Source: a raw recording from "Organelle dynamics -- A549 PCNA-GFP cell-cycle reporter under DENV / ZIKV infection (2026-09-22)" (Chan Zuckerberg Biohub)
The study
A549 human lung adenocarcinoma cells, endogenously tagged with PCNA-GFP, were left uninfected or infected with Dengue or Zika virus (MOI 5) and imaged in 3D on a light-sheet and label-free microscope. There are 28 fields per condition, one well each; the collection allows cell-cycle behaviour and cell state to be compared across conditions.

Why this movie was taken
It is one field of the Zika well (C4), not chosen for what it shows, and it may be uneventful. Left panel: fluorescence, white = PCNA-GFP, a reporter of DNA replication foci in S phase. Right panel: label-free phase of the same field, one plane. No channel reports which cells are infected. 91 frames, 30 min apart, 3 h to 48 h after infection; virus was added before filming. 0.227 µm per pixel. Fluorescence is a projection that may not span the cells' whole depth, reduced in size, at gamma 0.55 and fixed contrast; the brightest parts can saturate. Bleaching, drift and focus are not corrected. Fields of one well can overlap, so they are not independent replicates.

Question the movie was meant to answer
How do the PCNA signal, cell-cycle progression and the form of the cells behave over time in a Zika-exposed culture, and do they differ from the uninfected and Dengue wells?

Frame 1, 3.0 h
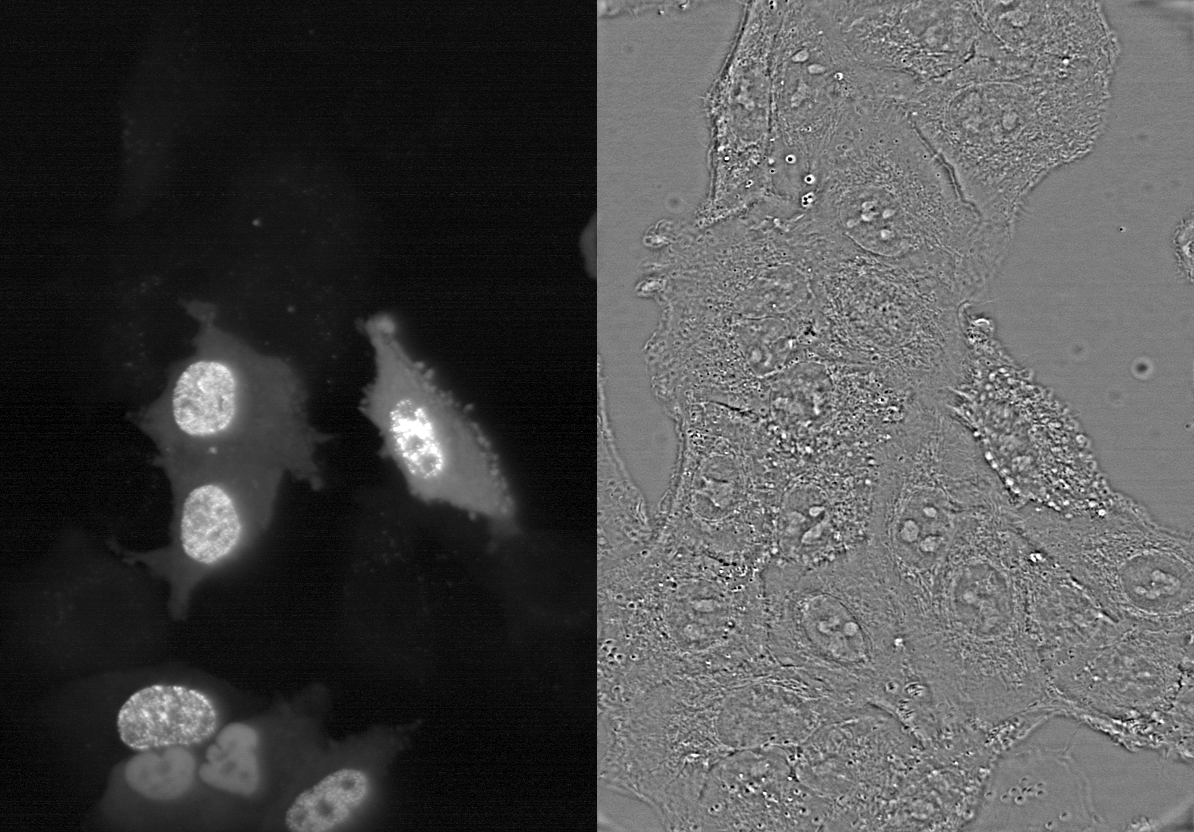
These are A549 lung epithelial cells growing as a spread sheet with open edges. PCNA is the sliding clamp that tethers DNA polymerase to its template. It is diffuse in the nucleus in G1 and G2 and gathers at replication sites in S phase, typically as fine foci early and fewer, coarser ones late, so its pattern gives the cell-cycle stage. Zika, by contrast, copies its RNA in the cytoplasm on remodelled ER membranes. The experiment asks whether infection alters S-phase progression, division, cell shape or survival. At 3 h, entry and early translation are probably under way, but nothing here shows which cells are infected.

Only about seven nuclei carry clear PCNA-GFP, while phase shows many more nuclei with prominent nucleoli, so most cells express little or no reporter and their cycle stage is unreadable. At least four reporter-positive cells are replicating DNA. Two neighbours share a fine, dense pattern, perhaps as sisters in step. The spindle-shaped cell at the sheet's edge has coarse, bright foci, probably mid-to-late S, although saturation blurs its staging; its granular cytoplasm and knobbly margin may reflect retraction or stress. Two smooth, dimmer nuclei are outside S phase, in G1 or G2. The sheet otherwise looks flat and attached, with no clear mitosis or widespread damage.

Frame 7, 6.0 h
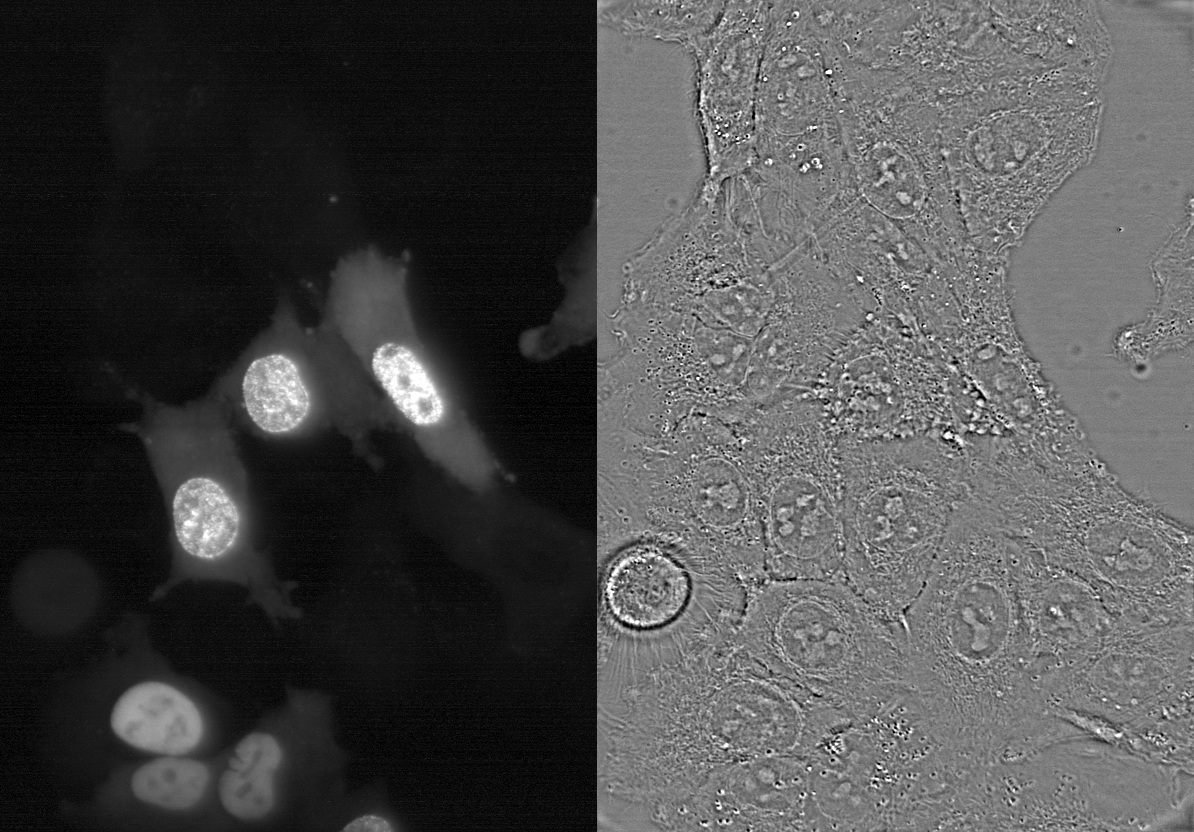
The cycle is running normally in several cells at 3–6 h. The lower-left nucleus finished replicating its DNA: its PCNA pattern coarsened into sparse, bright foci by 4.5 h, then turned smooth by 5.0 h. This is the expected late-S sequence, with clamps unloading as the last regions are copied, so the cell is now in G2. Its two smooth neighbours stayed outside S phase.

A weakly expressing cell on the left entered mitosis between 5.5 and 6.0 h. It rounded up on radiating retraction fibres, with faint PCNA spread through the rounded cell, as expected after nuclear envelope breakdown.

The paired cells moved apart while still replicating, their foci becoming slightly patchier. The spindle-shaped cell lost its knobbly blebs, spread a broad front and joined the sheet, so its stress or retraction was reversible. Its foci now look finer and denser, which makes my mid-to-late S staging doubtful; nuclear compaction probably exaggerated their coarseness. None of this identifies infected cells.

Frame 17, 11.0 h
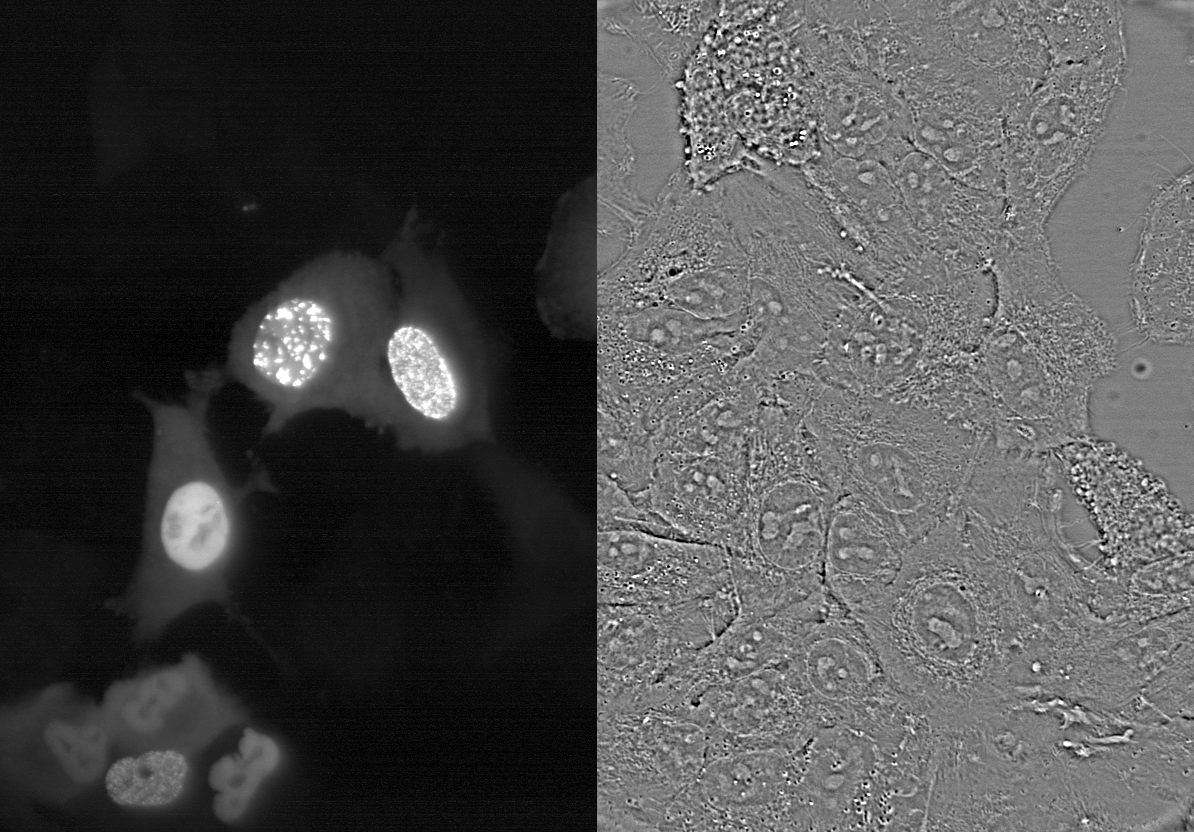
The cells keep replicating and dividing through 6–11 h. In the pair, one cell's PCNA coarsened into sparse clusters by 9.5 h and was smooth by 10.0 h, so clamps were unloaded and it entered G2. Its partner reached coarse, late-S foci by 11.0 h, lagging by about an hour or more, which still fits sisters that drifted apart. The former spindle-shaped cell retains fine, dense foci, supporting the revised, earlier staging; its S phase has lasted at least 8 h.

The lower-left G2 cell rounded up by 6.5 h, with a darker band across it that is probably the metaphase plate, and divided by 7.0 h, so G2 lasted only about 1.5 h. PCNA filled its two blebbing daughters, which then flattened; their dim, smooth nuclei regained PCNA only gradually, from 7.5 h onward. Their small neighbour was in G1, as its first foci appeared between 7.0 and 7.5 h.

Several unlabelled or weakly labelled cells also rounded up and reappeared as pairs. The granular patches at the sheet's edges are probably re-spreading daughters rather than virus-damaged cells. Any early Zika replication is not visibly blocking the cycle here.

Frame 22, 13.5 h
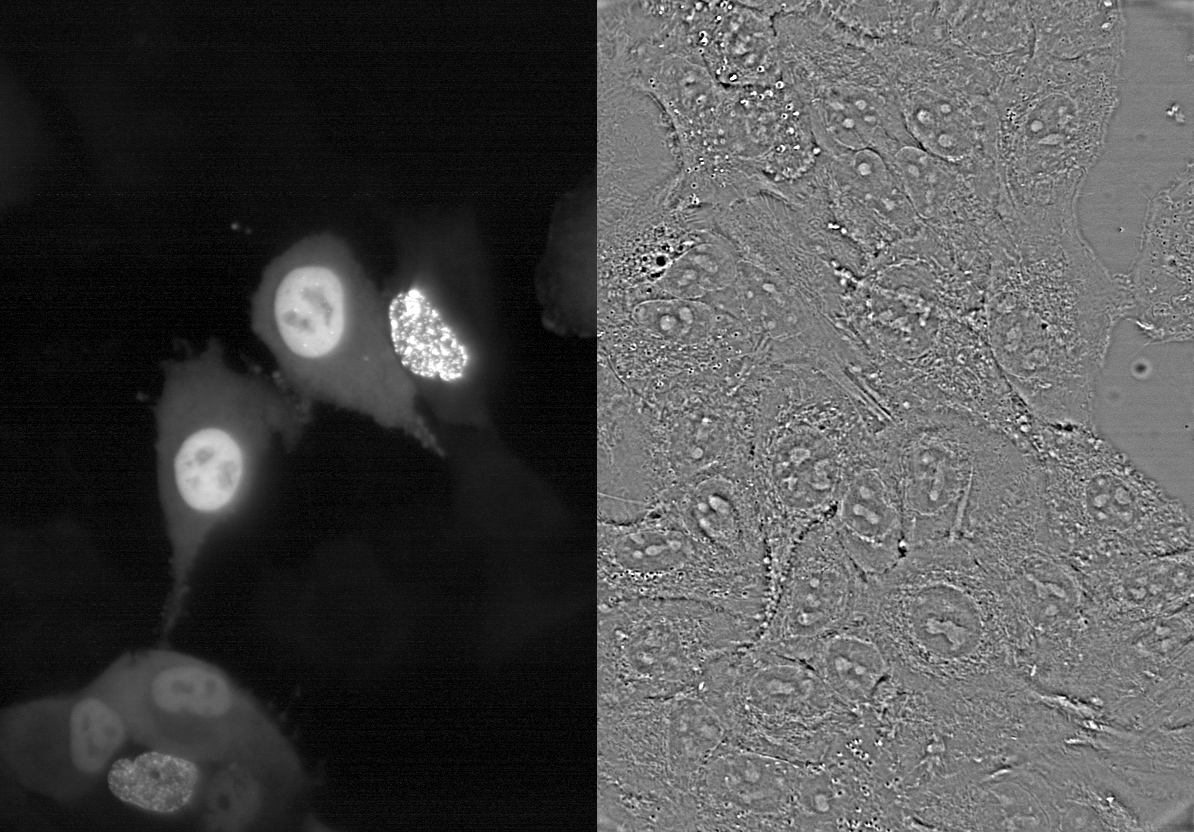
The second of the paired cells finishes copying its DNA, between 11.0 and 11.5 h: within one frame its coarse PCNA clusters give way to a smooth nuclear pool with dark nucleoli, as clamps are unloaded and it enters G2. The few tiny specks that persist are probably last replication sites or repair. It trails its partner by about 1.5 h. The partner has stayed smooth for at least 3.5 h without rounding, still compatible with G2 and longer than the lower-left cell's 1.5 h.

The former spindle-shaped cell moves from fine foci to uneven, coarser clusters by 13.5 h, so it is nearing late S after at least 10.5 h. That may be slow, but one cell cannot tie it to Zika. The small lower neighbour is still replicating.

The lobed, weakly labelled cell loses well over half of its nuclear PCNA between 11.0 and 11.5 h while its cytoplasm brightens. It stays flat, with its nucleus and nucleoli still visible, so mitosis or re-spreading explains this poorly; a leak through a ruptured nuclear envelope is a better guess. PCNA has not returned by 13.5 h. Both granular patches flatten, supporting recovery rather than lysis.

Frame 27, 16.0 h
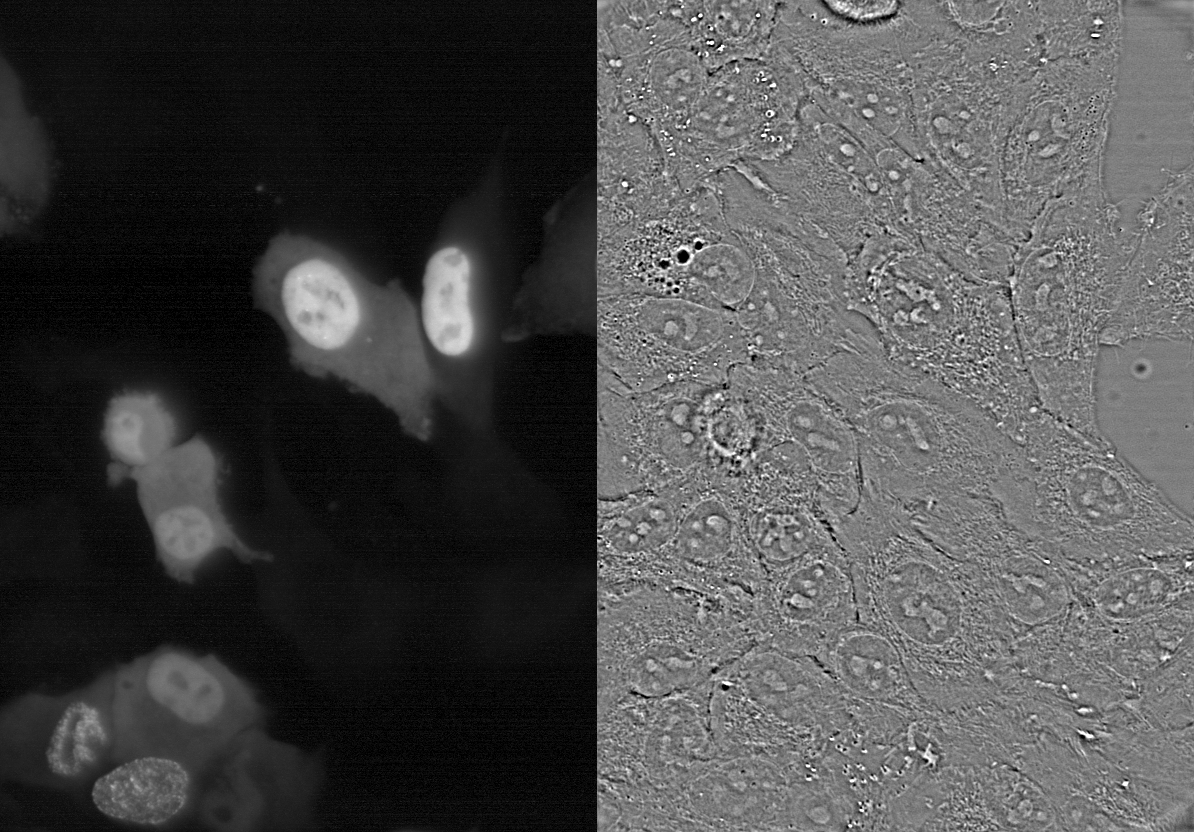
The cycle keeps turning over: one cell divides, one leaves S phase and another enters it. The paired cell that became smooth by 10.0 h rounds up by 14.0 h, and its PCNA fills the cell evenly, as expected once the nuclear envelope breaks down. By 14.5 h it is two daughters, so G2 lasted roughly 4 h. PCNA re-concentrates in their reforming nuclei from 15.0 h, probably by nuclear import; one daughter spreads quickly while its sister stays rounded.

The former spindle-shaped cell's coarse late-S clusters give way to a smooth pool between 14.5 and 15.0 h, with a few peripheral specks fading by 16.0 h. It is now in G2 after at least 11.5 h of S phase. The other paired cell remains smooth, now about 4.5 h into probable G2.

In the lower-left group, a smooth nucleus gains clear foci by 15.5 h, so G1 gave way to S phase; its small neighbour is still replicating. Nothing here shows a virus-imposed block.

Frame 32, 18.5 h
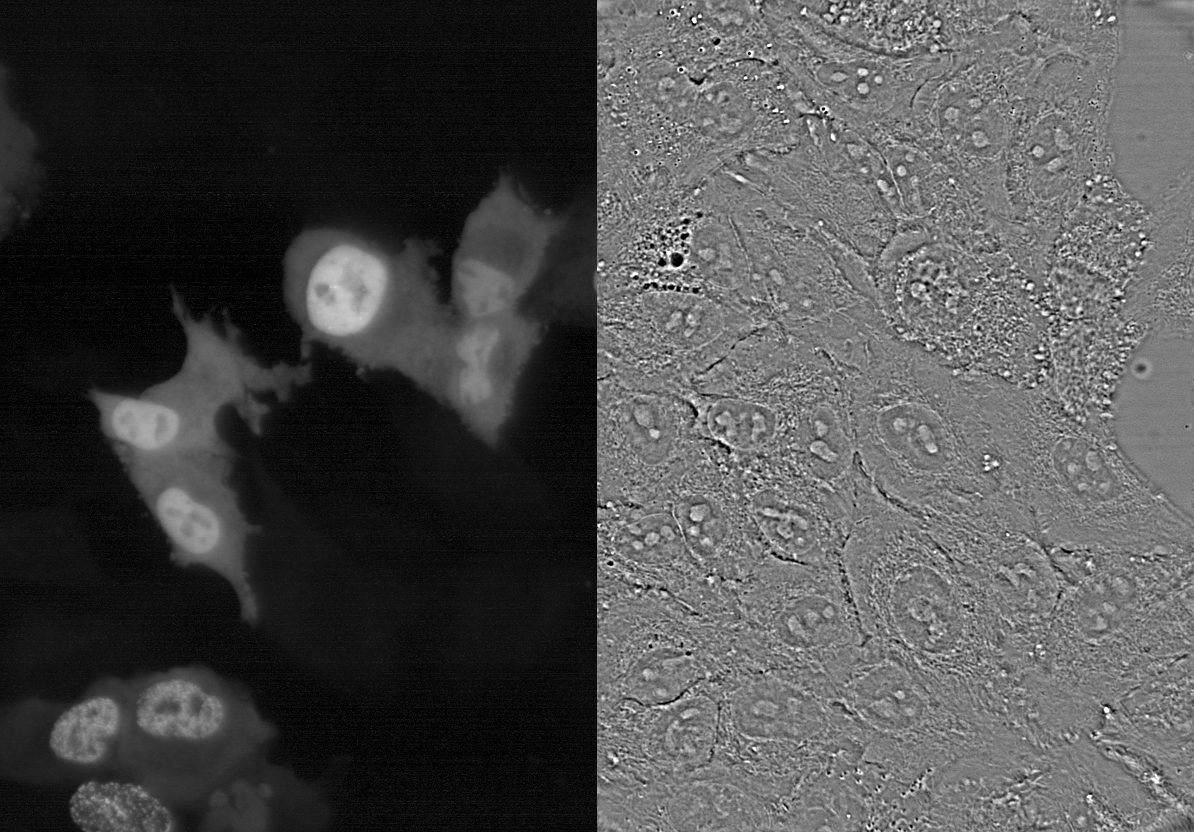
Both ends of the cycle advance: one cell divides while another starts copying its DNA. The former spindle-shaped cell, smooth since 15.0 h, still holds its PCNA in the nucleus at 16.5 h, but by 17.0 h it is a sphere with PCNA spread evenly after nuclear envelope breakdown. By 17.5 h it is two daughters, so G2 lasted only about 2 h after an S phase of at least 11.5 h. The daughters re-spread with blebby edges, and PCNA re-concentrates in their nuclei from 18.0 h. The lower daughter's nucleus already looks pinched into lobes by 18.5 h, probably from uneven reassembly.

The remaining paired cell does not divide. It stays smooth and flat, now about 7 h into presumed G2, against the 4 h its partner needed.

That partner's slow daughter has now flattened and extended ruffled protrusions, and both sisters have smooth G1 nuclei.

In the lower-left group, the last smooth nucleus gains distinct foci between 16.5 and 17.0 h, entering S phase about 1.5 h after its sister. If both were born around 7 h, G1 lasted roughly 8.5–10 h. Their small neighbour is still replicating, after about 11 h.

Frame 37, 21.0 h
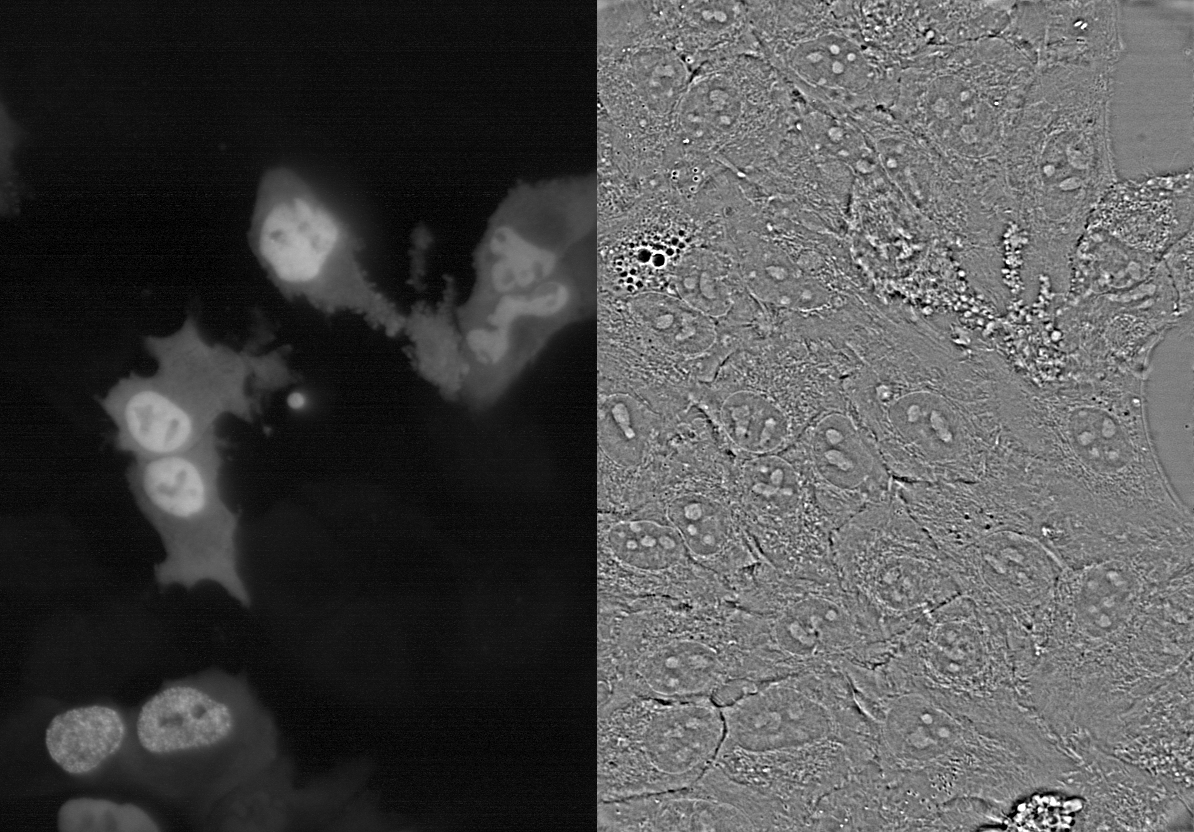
The small lower neighbour finishes copying its DNA. Its PCNA condenses into a few large late-S clusters by 19.5 h, then becomes smooth between 20.0 and 20.5 h as clamps are unloaded. It is now in G2 after roughly 13 h of S phase; only an uninfected comparison could show whether that is unusual. The two lower-left nuclei above it keep dense, fine foci.

The undivided paired cell is still in presumed G2 after about 9.5 h, without PCNA dispersal, more than twice its partner's G2. From 19.5 h it pulls its body up around the nucleus, leaving a thin, beaded tail and membrane remnants on the substrate. This could be migratory retraction, premitotic withdrawal or stress.

Beside it lie the two daughters born at 17.5 h. One has an elongated, strongly lobed nucleus and its sister's is also irregular. As the lobes appeared within about an hour of division, abnormal post-mitotic reassembly is more likely than later squeezing. An unlabelled cell rounds up with a metaphase-like plate at 19.5 h and two smaller nuclei occupy its place by 21.0 h, a probable division. Another, at the lower edge, becomes a refractile, heavily blebbed ball from 20.5 h, probably dying.

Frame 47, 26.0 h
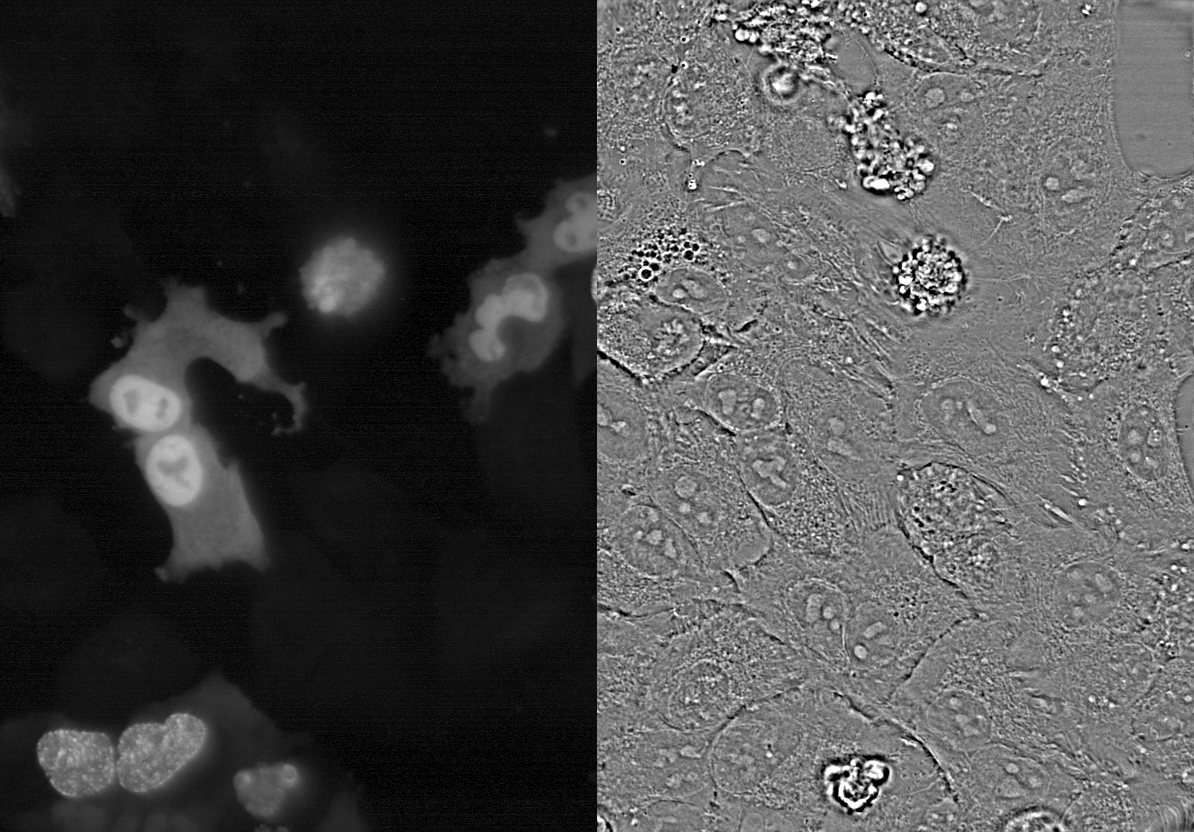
The undivided paired cell, after about 14 h of presumed G2, probably starts to die without having entered a normal mitosis. Its retraction at 21.0 h was reversible, as it re-spreads by 22.0 h. Its smooth nucleus then becomes lobed and covers about 40% more area than before the retraction, but its total PCNA barely changes and no foci return; flattening or swelling is therefore likelier than another round of replication. By 24.0 h it has pushed out a bud, perhaps a herniation through weakened lamina. By 26.0 h the cell has collapsed into a small ball covered in blebs, which looks more like apoptosis than the evenly filled mitotic cells here.

Two unlabelled masses at the upper edge also become heavily blebbed, and a shrunken PCNA-positive body drifts in near the lower-left group, so several cells may be dying. Zika can kill cells at this stage, but infection is unmarked.

Elsewhere the cycle continues. Two unlabelled cells draw in and reappear as blebby pairs at 24.0 and 25.5 h, then flatten, as dividing cells do. The lower-left pair's foci become patchier after roughly 9–10.5 h of S phase, while the sisters born at 14.5 h remain smooth, presumably in G1 after 11.5 h.

